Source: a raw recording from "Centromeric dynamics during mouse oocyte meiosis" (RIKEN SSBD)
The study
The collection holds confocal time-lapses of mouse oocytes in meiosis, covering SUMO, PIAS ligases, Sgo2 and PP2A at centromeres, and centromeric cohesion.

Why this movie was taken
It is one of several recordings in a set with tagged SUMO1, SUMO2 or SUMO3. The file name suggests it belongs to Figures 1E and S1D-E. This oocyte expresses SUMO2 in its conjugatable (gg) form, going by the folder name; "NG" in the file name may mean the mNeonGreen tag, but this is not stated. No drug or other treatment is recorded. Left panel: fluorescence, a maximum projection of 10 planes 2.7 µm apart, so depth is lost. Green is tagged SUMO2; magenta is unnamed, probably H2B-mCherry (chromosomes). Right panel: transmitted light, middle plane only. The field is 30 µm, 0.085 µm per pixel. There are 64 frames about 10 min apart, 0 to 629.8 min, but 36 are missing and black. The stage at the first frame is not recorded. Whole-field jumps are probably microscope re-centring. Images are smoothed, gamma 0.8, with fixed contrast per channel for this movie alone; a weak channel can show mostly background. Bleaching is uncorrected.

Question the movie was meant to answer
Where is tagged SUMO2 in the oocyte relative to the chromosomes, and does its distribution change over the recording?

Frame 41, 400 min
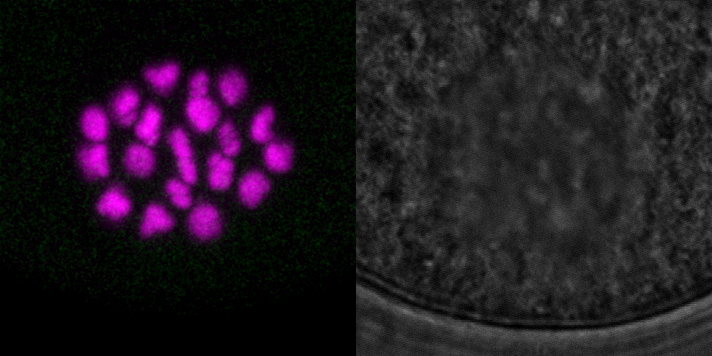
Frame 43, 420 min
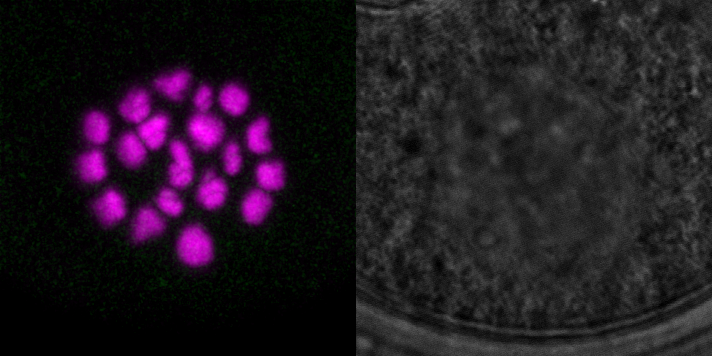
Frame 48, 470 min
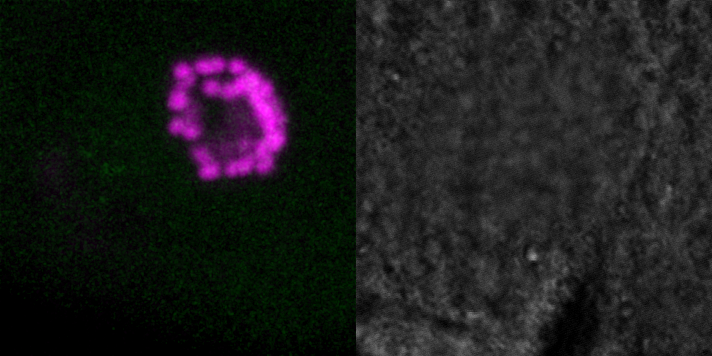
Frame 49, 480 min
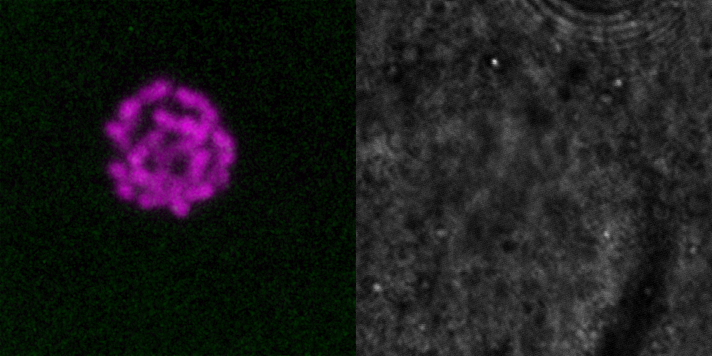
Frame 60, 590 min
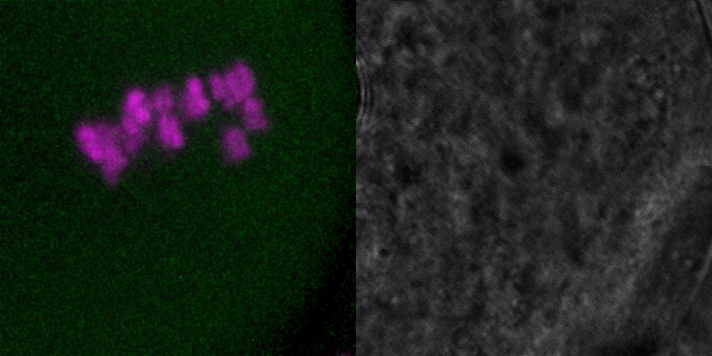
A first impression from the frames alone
Chromosomal SUMO2 sharpens from a coat into discrete foci, several at chromosome ends. Seen: SUMO2 is spread over the set with only a few small foci at 480 min, then forms about 10-15 paler foci at 520 min, several at the ends of rod-like bodies. Known: mouse chromosomes are telocentric, so centromeres lie at ends. Inference: arm SUMO2 may be removed before centromeric SUMO2, leaving pericentromeric protection or the inner centromere marked last. Loosening of the set alone could make existing foci easier to resolve.

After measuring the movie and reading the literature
SUMO2 coat gives way to spots after anaphase
In 2 of 4 mouse eggs filmed with the tag protein SUMO2, and the one with SUMO3, a coat of SUMO over the chromosomes after the first division gives way to a spottier pattern that then fades, probably centromere-linked SUMO of the kind already described in mouse eggs.

The tests this claim most needs, a centromere marker and 3D profiles along single chromosomes, cannot be run on projected two-colour movies, and my crude test for foci at chromosome edges came out negative. What follows is about distribution, not centromere identity or function.

Once homologous chromosomes part in meiosis I, sister chromatids must stay joined near the centromere until meiosis II. In this oocyte, SUMO2 foci at 520 min are real: 12 peaks remain after subtracting an H2B-proportional coat, against about one expected from noise, and none at 590 min. The coat is clearest at 470 min, one frame before the reader's start. Frames 49-50 are dim and frame 49 is already slightly spotty, so 49 to 53 is no smooth sharpening. Without the H2B correction, contrast hardly differs between frames.

The sequence recurs in SUMO2 L8 and SUMO3 L20, giving 2 of 4 SUMO2 oocytes and 1 of 1 SUMO3. In L8 the diffuse signal falls faster than the foci (median 8.0 to 1.3, peaks 16.1 to 11.7), but the number of peaks does not rise, so it is a gain in contrast. In L20 foci nearly double in brightness before the coat fades, and foci were already present in metaphase I, so the coat is not the first state there. SUMO2 L17 shows foci by eye that do not pass the noise model and no earlier coat. L16 is untestable. SUMO1 shows none, but its noise would hide them.

Could projection have made this? Partly. A compact set in a maximum projection gathers out-of-focus light and hides foci, and chromatin area grows as contrast rises in L8. Against this as the whole cause, the main set is no wider at 520 min than at 470-480 min, and L20 foci brighten with area up only 7%. I leave loosening plus projection about 20%.

The reader's idea that arm SUMO goes before focal SUMO is compatible with L8; in L20 the foci also gain signal. Enzymatic removal and protection of cohesin are untested.

The biology is largely known. The nearest paper I opened, PMC12436617, states that SUMO and PIAS are required for pericentromeric cohesin after anaphase I, and a review places SUMO2/3 at oocyte centromeres. The likely source, Ding et al. 2018, could not be read. Only the order of coat, contrast gain and fading might be new, and Figures 1E and S1D-E may already show it. I score it low.

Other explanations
1. Loosening plus projection (about 20% as the main cause). In a maximum projection with planes 2.7 µm apart, a compact set collects out-of-focus light, looks more coated, and hides foci; loosening lowers this haze, and small foci may fall between planes. For: L8 area grows 49% from frame 52 to 57 and L20 69% from 60 to 62 as contrast rises. Against: main frame 53 is no wider (8660 px) than 48-49 (9012, 11232); L20 foci nearly double from 57 to 60 with area up only 7%; L8 total falls 67.9k to 22.0k from 55 to 57 with area up 21%. Projected area does not measure 3D loosening, so this is not excluded; raw z-stacks would decide.
2. Noise or H2B thickness/bleed-through alone (under 5%). Against: null simulation, and main frame 60 with similar H2B and no foci. SUMO1 cannot serve here.
3. Depth or tilt differences between single main-movie frames (likely for the dim frames 49-50; about 5% as the whole cause). Against: repeats in L8 and L20.
4. Foci at telomeres or other non-centromeric bodies (about 15%). Even an end position would not separate centromere from proximal telomere in telocentric chromosomes.
5. Foci newly assembled rather than coat remnants. Favoured in L20 (brightening), not in L8 (dimming); undecided.

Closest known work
Nearest opened: PMC12436617, which says the SUMO pathway and PIAS are required for pericentromeric cohesin after anaphase I, citing Ding 2018; same stage and place, but no SUMO distribution over time in the passages read.
PMC8206635 (opened): review stating SUMO2 and SUMO3 co-localise to the centromeric region in MI and MII mouse oocytes (Feitosa 2018); same place. Differs: tagged SUMO2 foci here were not above noise in metaphase I (main, L8) or at main frame 60; SUMO3 L20 metaphase I foci agree.
Ding et al. 2018 (no PMC id, not opened): probably the same data.
PMC11496499 (opened in part): SUMO-2/3 with Aurora-B in mouse oocytes, fixed stages.
PMC9194678 (opened in part): SUMO at pericentromeric heterochromatin in prophase oocytes.
PMC8013787, PMC8629431 (opened in part): cohesin deprotection; no SUMO result in passages read.
PMC6679583 (abstract only): SUMO in C. elegans oocyte anaphase.
Left as possibly new: only the order coat, contrast gain, fading, and the source may already show it.

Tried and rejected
Simple threshold peak counts do not separate coat from foci: main 48 gives 21 peaks and 53 gives 22. Replaced by residuals after a fitted H2B-proportional coat with simulated noise; the result depends on that correction, since uncorrected CV barely differs. The null is too strict where background is uneven (negative z at main 50, L17 49, 53, 56). Peak/median ratios become meaningless when the median nears zero (21.2 at main 60). Edge-depth test gave no support for ends. Metaphase I controls: SUMO2 main and L8 not above the null; SUMO3 L20 positive from frame 43; SUMO1 not above it but insensitive. L16 was not measured with the polar body masked out. Marker co-localisation, 3D single-chromosome profiles and foci per chromosome cannot be run on these projections.

